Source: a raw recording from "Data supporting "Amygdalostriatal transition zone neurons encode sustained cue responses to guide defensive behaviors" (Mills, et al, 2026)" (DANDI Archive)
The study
The authors image calcium in Drd1a- or Drd2-expressing neurons of the amygdalostriatal transition zone (ASt), between the amygdala and the tail of the striatum, in freely moving mice during a reward/shock tone task or contextual fear conditioning. They ask how these neurons represent threat and reward cues and how this relates to defensive behaviour.

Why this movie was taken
It is one of many recordings, not chosen for what it shows, and may be uneventful. Male Drd2-Cre mouse J908 is in the unconditioned (control) context on day 4 of contextual fear conditioning; the conditioned context was recorded separately. One-photon head-mounted Miniscope; the calcium indicator is not named and brightens when a neuron is active. Left: fluorescence, mostly out-of-focus glow. Right: local change from each pixel's baseline (30th percentile in this clip), smoothed, diffuse background subtracted; active cells are bright spots, paired light and dark edges are residual motion. The authors' motion-corrected movie, cropped; 5 raw frames averaged per frame, about 0.34 s apart, 59.57 s in all, starting 803 s into the recording. No stimuli or behaviour are given for the clip. Scale not recorded; view may be rotated or mirrored.

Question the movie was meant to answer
In the control context, which Drd2 neurons, if any, change their calcium signal, when, and for how long?

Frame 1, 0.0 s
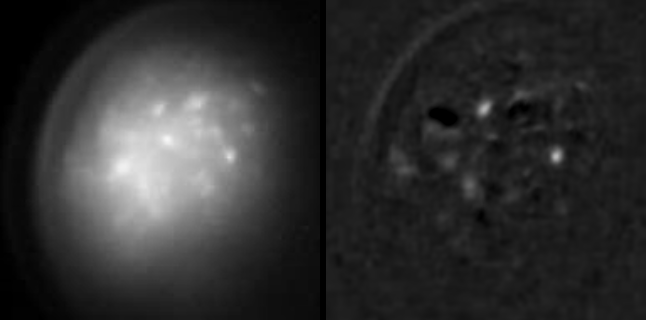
The Drd2-expressing neurons of the amygdalostriatal transition zone are mostly, as in the neighbouring striatum, GABAergic spiny projection neurons, and in other work they are the cells of this zone that contain the opioid peptide enkephalin [PMC13684785, a preprint]. In striatum such cells rest hyperpolarised and fire when converging excitatory input drives them up [PMC11057506]; D2 receptors, coupled to Gi, let dopamine lower that firing [PMC8773425]. Spiking opens voltage-gated calcium channels, so the indicator brightens quickly and then fades over about one to a few seconds as calcium is cleared and unbinds, which makes it a slow proxy for firing. The clip asks which of these neurons are active, and for how long, while the mouse is in a context not paired with shock.

Activity is sparse at the start. Two compact, soma-sized spots stand well above their own baselines, one in the upper middle of the population and one near its far edge, so these two neurons have probably fired just before or during this frame. Several fainter, blurrier patches may be weaker or deeper cells, or neuropil. Other cells that are bright in raw fluorescence barely register as change, so they are near baseline rather than newly active. A large dark patch at the near edge and a smaller one beside the upper-middle cell lie below their clip baselines: cells there may be quieter now than later, though tissue movement or background subtraction could also produce them.

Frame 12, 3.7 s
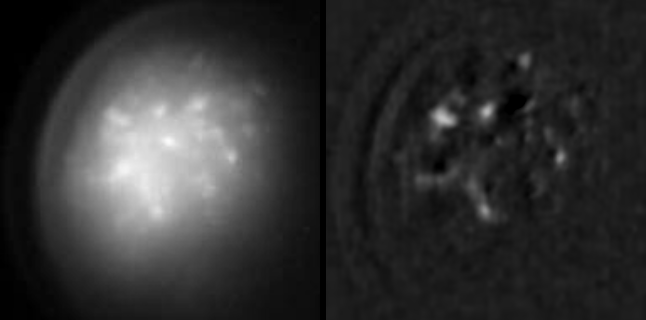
A Drd2 neuron, or a tight cluster of them, at the near edge of the population becomes active over about three seconds. Its site was the dark patch noted earlier. It returns to baseline by 1.3 s, then climbs well above it by 3.7 s, and a matching bright spot emerges in the raw fluorescence, which favours a cell that was quieter at the start. A ramp this slow probably reflects repeated spikes adding calcium faster than it is cleared, rather than one brief burst.

A second neuron, at the lower end of the population, also rises gradually from about 1.3 s. The upper-middle neuron stays bright throughout, too long for a single short transient, so it is probably still firing. The far-edge neuron weakens, consistent with slowing spiking and calcium clearance.

The rim also shifts, so tissue movement may contribute, especially to the deepening dark patch beside the upper-middle cell and the faint late spot above it.

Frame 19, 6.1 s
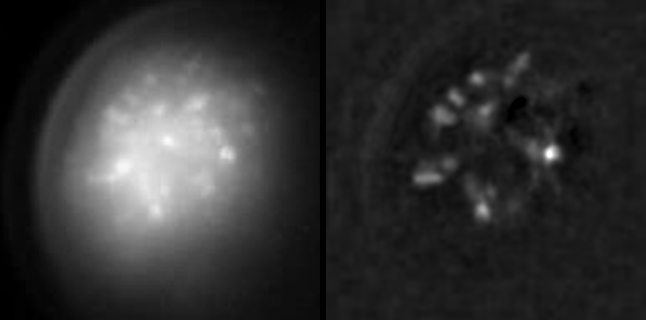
Several more Drd2 neurons become active, one after another rather than together, so this looks like staggered recruitment, not a population-wide burst. Along the near side of the population, an elongated source climbs within about 0.7 s, peaks near 4.4–4.7 s and then loses half its signal in about two seconds. This fits a brief spike burst followed by calcium clearance. Its stretched shape, matched in raw fluorescence, may be a soma with a proximal dendrite, or two adjoining cells.

Next to the near-edge neuron, which is now fading, one spot separates by 4.0 s and another emerges from 4.4 s, probably separate cells. The far-edge neuron that was bright at the start, and had faded to baseline by 4.7 s, fires again: it rises from about 5.0 s to become the strongest by 6.1 s, and faint strands around it could be dendrites. The lower-end neuron stays elevated while the upper-middle one weakens; the glow that spreads beside it at 5 s could be a deeper cell.

The rim's motion bands subside by 5.4 s, yet these signals persist, so movement alone cannot explain them. The dark patch shrinks as they subside, supporting a partial motion contribution there.

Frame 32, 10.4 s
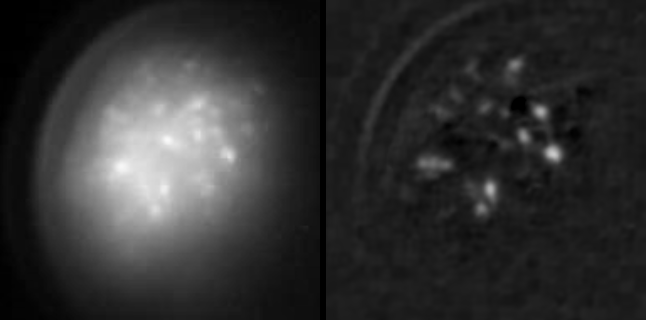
The active ensemble turns over: Drd2 neurons hand activity from the near edge to the top, centre and far side, with no population-wide burst. The near-edge group dims steadily, consistent with calcium clearance after firing slows. Beside the fading elongated source, a parallel one brightens by 6.7 s, peaks around 7.4–8.1 s and declines; this favours adjoining cells or processes with separate activity over one soma and its dendrite. A source at the top edge also builds to a peak near 7.7 s.

The far-side neuron peaks by 6.7 s, then loses half its signal in just under three seconds. A central neuron appears at 7.7–8.1 s, peaks near 8.4 s, halves in about 1.3 s and is almost gone by 10.4 s, resembling a brief burst. Two more turn on between the centre and far side, one by 8.4 s with a peak near 9.4 s, the other from 9.4 s with a peak near 10.1 s. At the lower end, a neighbour overtakes the neuron active earlier.

The far-side cell's late rebound coincides with renewed rim movement, so it may not be firing. The upper dark patch persists through calmer frames, making a neuron quieter than its clip baseline more plausible.

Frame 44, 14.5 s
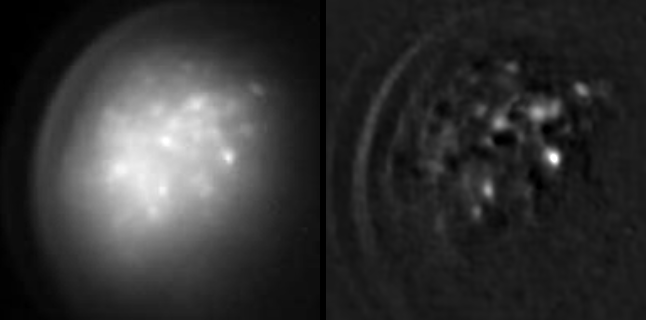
Activity keeps shifting to the far side of the population, where one Drd2 neuron dominates. It climbs from about 10 s to a peak near 12.5 s before easing. Because it remains bright while the rim's motion bands weaken, the rebound I doubted earlier now looks like real, probably repeated, firing.

A neuron at the upper far edge turns on from 11.8 s, rises over one to two seconds and stays elevated, with a matching spot in raw fluorescence. The lower of the two recently recruited cells fades by about 12 s, and the near-edge group dims almost to baseline, as expected when calcium is cleared after firing slows. The lower-end pair declines only slowly, so some spiking may continue.

From about 13.8 s, several sources around the upper dark patch brighten abruptly and the patch largely fills in. One is the upper of the two recently recruited cells, which had been fading since 9.4 s and now fires again; another lies between the patch and the centre and had been silent. This could be near-simultaneous local recruitment, but new dark patches appear nearby, so tissue movement or background subtraction may contribute; persistence would favour firing.

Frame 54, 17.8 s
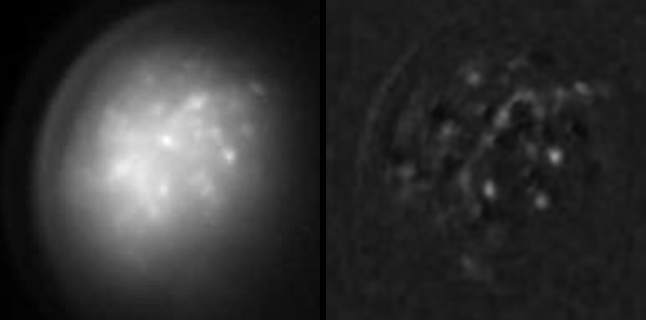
Activity in the ensemble wanes overall, though Drd2 neurons still fire one at a time. The dominant far-side neuron fades steadily over about three seconds, a decay no slower than that of other cells here, so clearance of its calcium could account for most of it. The sources around the upper dark patch stay bright through 15.5 s while the rim's motion bands subside, so at least part of their abrupt rise now looks like local firing. They then dim together, as expected when calcium is cleared.

The neuron nearer the top that was active near 5 s fires again, turning on by 15.1 s, peaking near 15.5 s and decaying, which resembles a brief burst. Below the dominant cell, another emerges at about 15.1–15.5 s, strengthens until about 16.8 s and then starts to fall; its rise over more than a second suggests a few spaced spikes rather than one volley. One lower-end neuron stays active while its neighbour fades.

As the upper cells dim, a thin curved band emerges and by 17.8 s extends toward the lower end. It could be neuronal processes, but its length and smooth course also suit a vessel edge revealed by movement or changing blood flow, so I would not count it as an active neuron.

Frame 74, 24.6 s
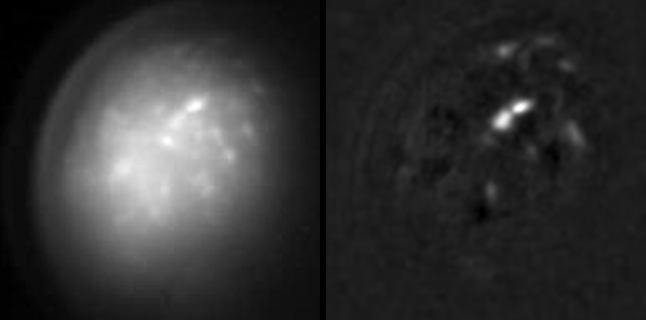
Activity narrows from scattered cells to two adjoining Drd2 neurons in the upper middle of the population. The upper one, lying on the site of the old upper dark patch, is rising by 21.2 s and continues to brighten, fitting repeated firing by a cell that had been quiet for most of the first 14 s. Its neighbour, which also burst near 14.8 s, is near baseline at 22.2 s but very bright by 23.6 s, suggesting a stronger, faster burst. By 24.6 s it eases slightly while the upper cell still climbs. These separate time courses favour two cells over one soma and its dendrite. Both show in raw fluorescence and persist as the rim's motion bands subside, so movement alone cannot explain them. They may share excitatory input, but one joint episode cannot establish that.

The formerly dominant far-side neuron and the one below it return to baseline. An outer near-edge source bursts briefly near 18.5 s. An elongated source farther up, bright by 18.8 s, fades over several seconds; strong rim motion at 20.2 s makes its shape unreliable. A top-edge source brightens by 24.6 s, perhaps another recruit.

The curved band breaks up, but the pair lies along its upper part, so that stretch may have included weak neuronal signal.

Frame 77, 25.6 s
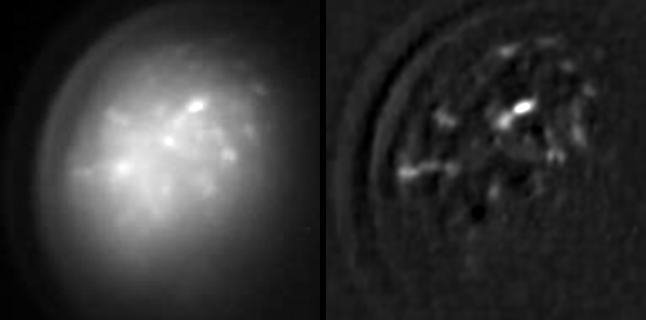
A wider group of Drd2 neurons begins to fire while the upper-middle pair diverges. The lower cell of the pair dims steadily over the second, as expected when firing slows and calcium is cleared, while the upper one stays very bright and probably keeps spiking. This strengthens the view that they are separate cells with independent activity, even if they shared a trigger.

At the near edge, the outer source that burst near 18.5 s appears faintly by 24.9 s and brightens through 25.6 s, and a thin stretch extends from it along the elongated site active near 8 s. The near-edge neuron that ramped up in the first seconds rises with them, and weaker rises start at the upper far edge and far side. These onsets fall within about a second and grow in step with strong motion bands at the rim, so a tissue shift could exaggerate them. But they occupy sites that fired before in calmer frames and have counterparts in raw fluorescence, so firing is the likelier source. Their closeness could reflect shared excitatory input, perhaps linked to the animal's own movement, which the clip does not report. The top-edge source fades slightly, without further recruitment there.

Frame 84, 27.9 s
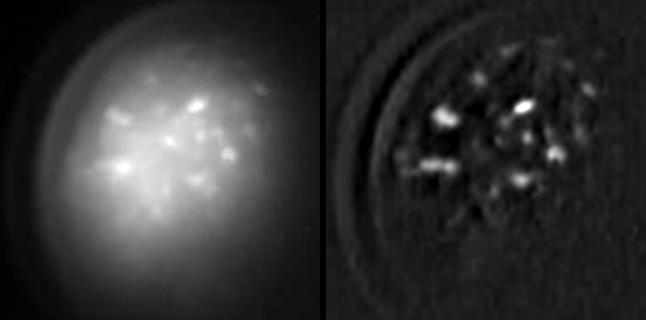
The Drd2 ensemble widens again, with several neurons recruited within about two seconds but on separate schedules. Between the bright pair and the far side, the small neuron seen at 10 s reappears at 25.9 s, peaks near 26.9 s and then dims. The far-side neuron that dominated around 12.5 s rises with it, as it did near 10 s, peaks near 26.6 s, dips and is climbing again by 27.9 s; a weaker cell nearer the top rises with them. Such closely timed onsets could reflect shared excitatory input. Below them, another neuron turns on only at 27.3 s and is still climbing, while the near-side neuron, the one that ramped up in the first seconds, builds steadily throughout, probably through repeated firing.

The rim's motion bands persist, but one shift would not easily produce these different rises and decays, so much of this signal looks neuronal. At the near edge, the outer spot fades as the inner stretch strengthens into two lobes at the elongated site active near 8 s, favouring cells or processes with separate activity.

The upper cell of the pair remains very bright; its partner falls to about a fifth of its peak.

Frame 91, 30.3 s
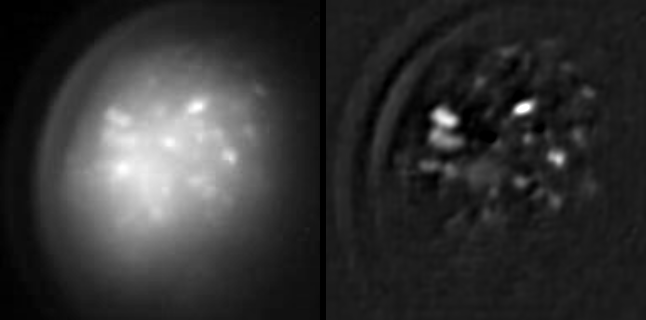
A new Drd2 source turns on beside the near-side neuron, while much of the recent ensemble winds down. It is absent at 28.9 s, clear by 29.6 s and still strengthening at 30.3 s, with a matching rise in raw fluorescence. Its start, well after its already bright neighbour's, favours a separate cell over a spreading dendrite. The near-side neuron stays very bright as the rim's motion bands weaken, supporting sustained firing there.

The near-edge lobes and a neuron on the lower side of the population dim gradually, as expected when spiking slows and calcium is cleared; less movement may exaggerate the near-edge loss. A far-side neuron strengthens until about 28.9 s, then eases. The upper cell of the former pair remains strongly elevated, so it probably keeps firing; its brief dip coincides with a momentary shift of the whole tissue and need not be a pause.

A faint central glow, broader than a soma, emerges by 29.6 s. It could be neuropil or a deeper cell, but the adjacent deepening dark area means tissue movement or background subtraction may contribute.

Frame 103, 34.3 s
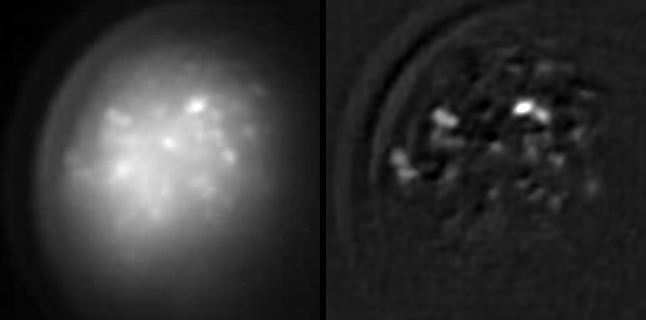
The Drd2 ensemble mostly winds down for about three seconds, then neurons that fired earlier in the minute fire again at two separate sites. The near-side neuron and its recently activated neighbour dim together, but the neighbour halves in about three seconds, as after other short bursts here, whereas the near-side cell needs almost twice as long. Its slower decline suggests that firing there tapers off rather than stopping abruptly. The bright far-side neuron also fades towards baseline, while the upper cell of the former pair stays strongly elevated, consistent with continued spiking.

By 33.7 s a source beside that persistent cell, on the side away from its former partner, is clear and strengthens to 34.3 s; its place is that of the neuron that burst at 9 and 14.5 s. At the outer near edge one source is on by 33.7 s, and the adjoining one, active near 25.6 s, follows by 34.3 s, both with counterparts in raw fluorescence. Their staggered onsets favour two cells, although a fresh dark patch alongside and shifting rim bands leave movement a possible contributor.

The broad central glow is gone by 31.0 s, making a sustained deeper cell unlikely.

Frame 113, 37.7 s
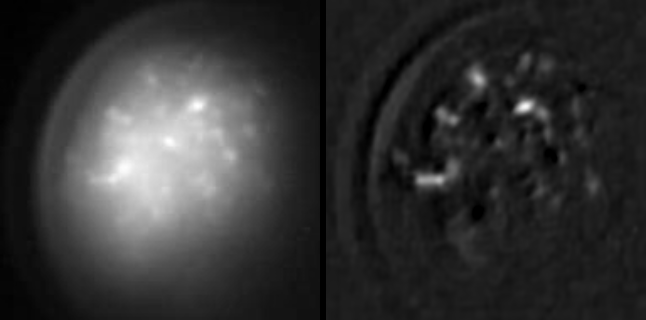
The Drd2 ensemble first winds down, then sites that were active earlier fire again on the near side. The two outer near-edge sources fade over about two seconds, resembling calcium clearance after brief firing, and the near-side neuron declines too. The persistent upper-middle cell eases but stays strongly elevated, probably still spiking, while its neighbour dims.

From 36.7 s, a diffuse, curved source appears between the near-side neuron and the top, then sharpens into a compact spot by 37.7 s. It lies where a neuron burst near 5, 15.5 and 27 s, so this is its fourth burst of the minute. Two weaker sources near the top rise at about the same time. The inner near-edge source also builds from 36.7 s, peaks near 37.0 s and is falling by 37.7 s. Beside it, the elongated source that burst near 4.5 s lights up again between 37.0 and 37.7 s, with a matching strand in raw fluorescence; it could be a cell with its dendrite, or adjoining cells firing together.

New dark patches and a broad, faint glow at the lower end appear with these last changes and may reflect a movement or focus shift. The elongated source's return at the same place with the same shape favours firing there.

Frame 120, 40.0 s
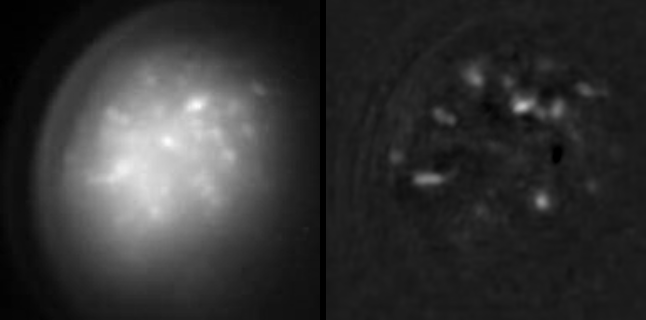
Drd2 activity shifts from the near side to the far side, where three neurons turn on while the rim's motion bands subside, so movement is a poor explanation for them. One, beside the persistent upper-middle cell and its neighbour, is faint at 38.4 s and clear by 39.0 s; another, lower down, sharpens from a diffuse patch over the same interval and peaks near 39.7 s. They start within a third of a second of each other, close enough to reflect shared input, though chance remains possible. A third, at the upper far edge, builds from about 39.0 s with a matching rise in raw fluorescence. All three sites had fired before, the first near 19 s, the second near 17 s and the third near 14 and 27 s.

The near-edge elongated source peaks near 38.4 s and survives the calm while dimming, favouring real calcium in a process or adjoining cells. Its inner partner is nearly gone by 39.0 s, a faster decay that fits a shorter burst, whereas the lower-end glow fades with the motion. Other near-side sources weaken, as expected when firing tapers. A far-side dark patch persists over a cell still bright in raw fluorescence, perhaps one less active than at its clip baseline.

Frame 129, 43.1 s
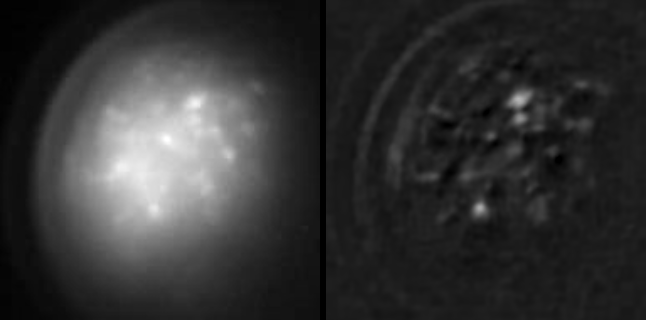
The Drd2 neuron at the lower end of the population that was active in the first 20 s turns on again as the far-side group recruited last winds down. It is faint at 40.4 s and climbs to 43.1 s, with a matching spot in raw fluorescence. It starts before the rim's motion bands strengthen, so probably repeated firing, not movement, drives the rise. Meanwhile, the lower far-side neuron fades over about two seconds, as expected when calcium is cleared. The near-edge strand and upper sources also dim.

The persistent upper-middle cell stays elevated in raw fluorescence while easing; its blurred, displaced look from 40.4 s follows small shifts of the tissue. A distinct spot emerges just below it and is clear by 43.1 s. This lies apart from the site of its former partner and had been near baseline until now, so it is probably another neuron joining in.

The far-side dark patch fills by 41.1 s as its raw spot brightens, supporting a cell that had been quieter than its baseline. Darkness returns nearby at 43.1 s amid widespread light and dark streaks, so that change, the central glow and the new small spots may reflect movement.

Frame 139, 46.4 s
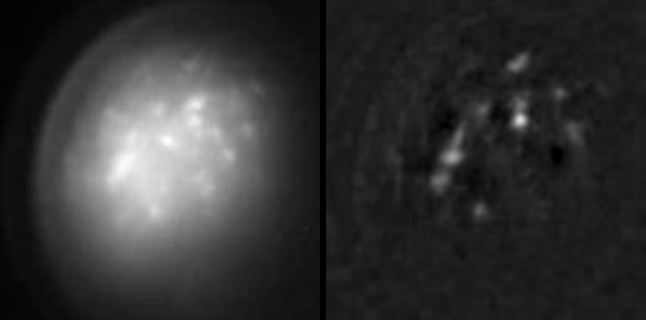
The Drd2 ensemble changes hands again: the upper-middle neuron, active since about 21 s, finally fades towards baseline while the cell just below it strengthens until about 45.4 s and stays bright. Their opposite courses again favour two independent cells, the upper one slowing its firing after some 25 s of elevated calcium.

On the near side, a thin strand emerges by 44.1 s and builds slowly. A near-edge neuron appears at 45.4 s, and by 46.4 s a compact, soma-like spot turns on between them. The strand could be that cell's dendrite, but it brightens about two seconds earlier, so local dendritic calcium or a separate elongated cell is also possible. A top-edge source rises from 45.8 s. These recruits strengthen as the rim's motion bands subside, favouring firing, whereas the central glow disappears with them. The lower-end neuron declines gradually.

The far-side dark patch deepens and persists in the calm, so its return, which I put down to possible movement, more likely reflects a quieter cell.

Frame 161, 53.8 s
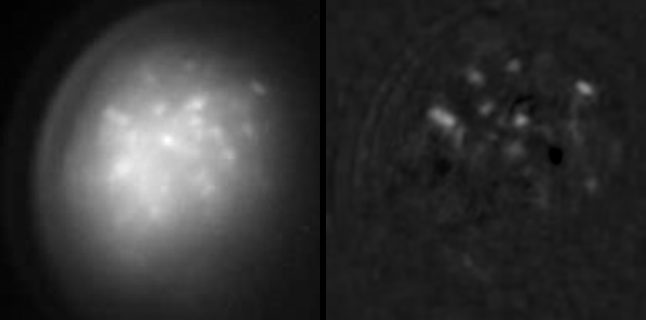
The Drd2 ensemble turns over again, and several cells fire for a second or third time. The near-edge neuron fades by 48.8 s and the soma-like spot by 51.5 s, leaving their site darker than baseline, while the lower-end neuron winds down. The strand outlasts that spot, so a separate elongated cell now looks likelier than its dendrite.

The central neuron that burst at 8.4 s bursts again, peaking near 48.1–48.5 s and halving in about 1.3 s. The former lower partner of the upper-middle pair appears by 48.8 s, outshines its neighbour at 50.1 s and is nearly gone by 53.8 s, as expected after a burst followed by calcium clearance. The upper-middle neuron seen at the very start also rises by 47.5 s and stays raised to 53.8 s, suggesting continued firing. At the far side, a lower-edge neuron peaks near 50.1 s and fades, whereas an upper-edge one is clear by 51.5 s and stays bright, with a matching raw spot.

By 53.8 s an elongated near-side source replaces a dark patch, also brightening in raw fluorescence; this is probably the neuron active around 30 s firing again. The arching glow near 47.5 s, broader than a soma, may be a deeper cell. The far-side dark patch persists, consistent with a cell staying quiet.

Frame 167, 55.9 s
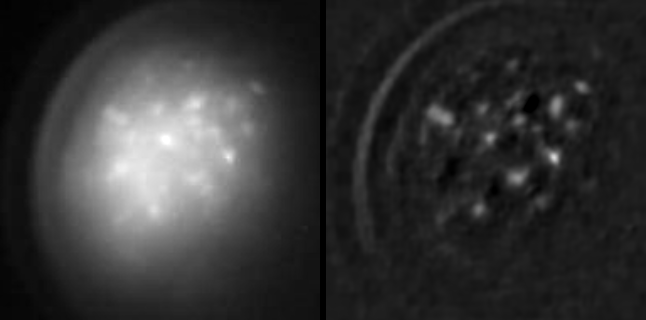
Recruitment swings back to the far side of the Drd2 population, and its clearest recruit is the cell that had been quiet. The far-side dark patch shrinks by 54.2 s, is gone by 54.5 s and becomes the brightest source by 55.9 s, with its raw spot brightening too. The change begins before the rim's motion bands strengthen, so this is probably a neuron passing from below its baseline into repeated firing, which supports the earlier reading of that patch.

Two neighbours start within the same half second: a lower one appears at 54.2 s and is fading by 55.9 s, like a brief burst, while an upper one turns on by 54.5 s, plateaus by about 55.2 s and holds. These are the same two that started together near 38 s, and a repeated joint onset makes shared excitatory input more plausible, though two episodes are few.

The near-side neuron dims gradually as calcium is cleared. A central spot, a lower-end spot and a late, irregular central-lower source grow alongside the rim bands and new dark patches, so movement may contribute to them; the last lies where a neuron burst near 28 s, which favours firing there.

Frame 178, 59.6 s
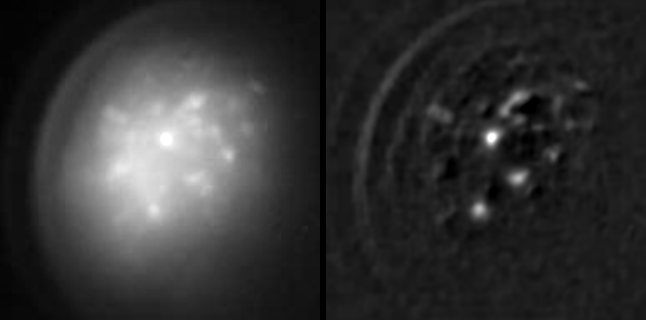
Activity passes from the far side to three Drd2 neurons running from the centre to the lower end of the population, each on its own schedule. The central-lower source, at the site that burst near 28 s, brightens sharply by 56.5 s, peaks near 57.2 s and then eases, resembling a burst followed by calcium clearance. The central neuron instead climbs throughout and is the brightest cell by 59.6 s, probably through repeated firing, while the lower-end neuron, in its third active spell, rises more gently and holds. The rim band weakens only slightly, so movement is not excluded, and it probably inflates the central cell's climb; but all three brighten in raw fluorescence even when followed through the shift, and one shift would not give three different time courses.

The recently recruited far-side cells fade, as does the near-side neuron, consistent with firing tapering off. A curved source in the upper middle strengthens until about 58.9 s, but the dark area beside it spreads too, so a process or adjoining cells cannot be separated from a local tissue shift.

Across this minute in the control context, activity was staggered, lasting from about a second to some 25 s per cell, and most sites fired more than once; without behaviour, its trigger remains unknown.

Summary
Drd2-expressing neurons of the amygdalostriatal transition zone are probably mostly inhibitory, enkephalin-containing spiny projection cells [PMC13684785, a preprint] that stay quiet until converging excitation makes them fire. Firing admits calcium, which brightens the indicator and then decays, here typically halving in about 2.4 s.

Over this minute, a changing subset was active, at most about 10 of 24 followed sites at once. Near-side cells rose from 1 to 6 s, then activity passed to a far-side neuron that dominated from about 11 to 15 s. Two adjoining upper-middle neurons brightened from 21 to 24 s; the lower soon faded, while signal at the upper site persisted until about 46 s. Near-side neurons were prominent around 26–34 s, and smaller groups fired near 37–40 s. A lower-end neuron rose by 43 s. The far-side site became a dark patch, then brightened again at 54–56 s. By 59.6 s a central neuron was brightest, with a central-lower and a lower-end cell also active. No population-wide burst appeared, and onsets were not clustered beyond chance.

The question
The movie answers this partly. Several Drd2 neurons clearly change their signal in the control context: the far-side cell (14.5 s), the near-side and upper-middle cells (30.3 s), the lower-end cell (43.1 s) and the central cell (59.6 s). All have matching raw spots, and their rises remain when tissue shifts are followed. Most elevations last about 1–8 s; the longest, at the upper-middle site, lasts about 25 s, though adjoining cells may be merged there. The central rise is cut off by the clip's end and partly inflated by movement.

Weak sources during rim motion remain uncertain, as does the number of cells. One minute from the same mouse in the conditioned context also shows only a subset of sites active at any time; two single clips, without behaviour, cannot show whether this activity relates to safety, movement or freezing.

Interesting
1. The upper-middle site stays elevated for some 25 s. This could reflect repeated firing under sustained input, or several merged cells. I am confident of the elevation, less of its source. Cell-by-cell signal extraction, two-photon imaging or electrophysiology could test it.

2. Neighbours often act independently, as when the cell below the upper-middle one strengthened while that one faded (43–46 s), and nearby sites rose together no more than distant ones. Sparse striatal imaging also found distance-independent correlations [PMC11057506], whereas other studies report co-active neighbours [PMC12844889]. Separate inputs would explain this; local inhibition through axon collaterals, known between striatal projection neurons [PMC8445048], is a guess. Confidence is low from one minute. Pairwise correlations across the session against shuffled data, then paired recordings in slices, could test it.

3. Most sites fire repeatedly: the far-side one is bright at 14.5 and 30.3 s, dark at 43.1 s and bright again by 55.9 s; the lower partner of the upper-middle pair bursts near 15, 24 and 49 s; and two far-side cells start together near both 38 and 54 s. These may be recurring ensembles tied to a behavioural state. Rises coincide weakly with faster tissue shifts, which could be the mouse moving or residual artefact; in the tail of the striatum some indirect-pathway neurons fire at movement onset [PMC9897731]. Reuse of sites is fairly secure; the link to behaviour is speculative. Aligning tracked cells to video, in both contexts, would test it.

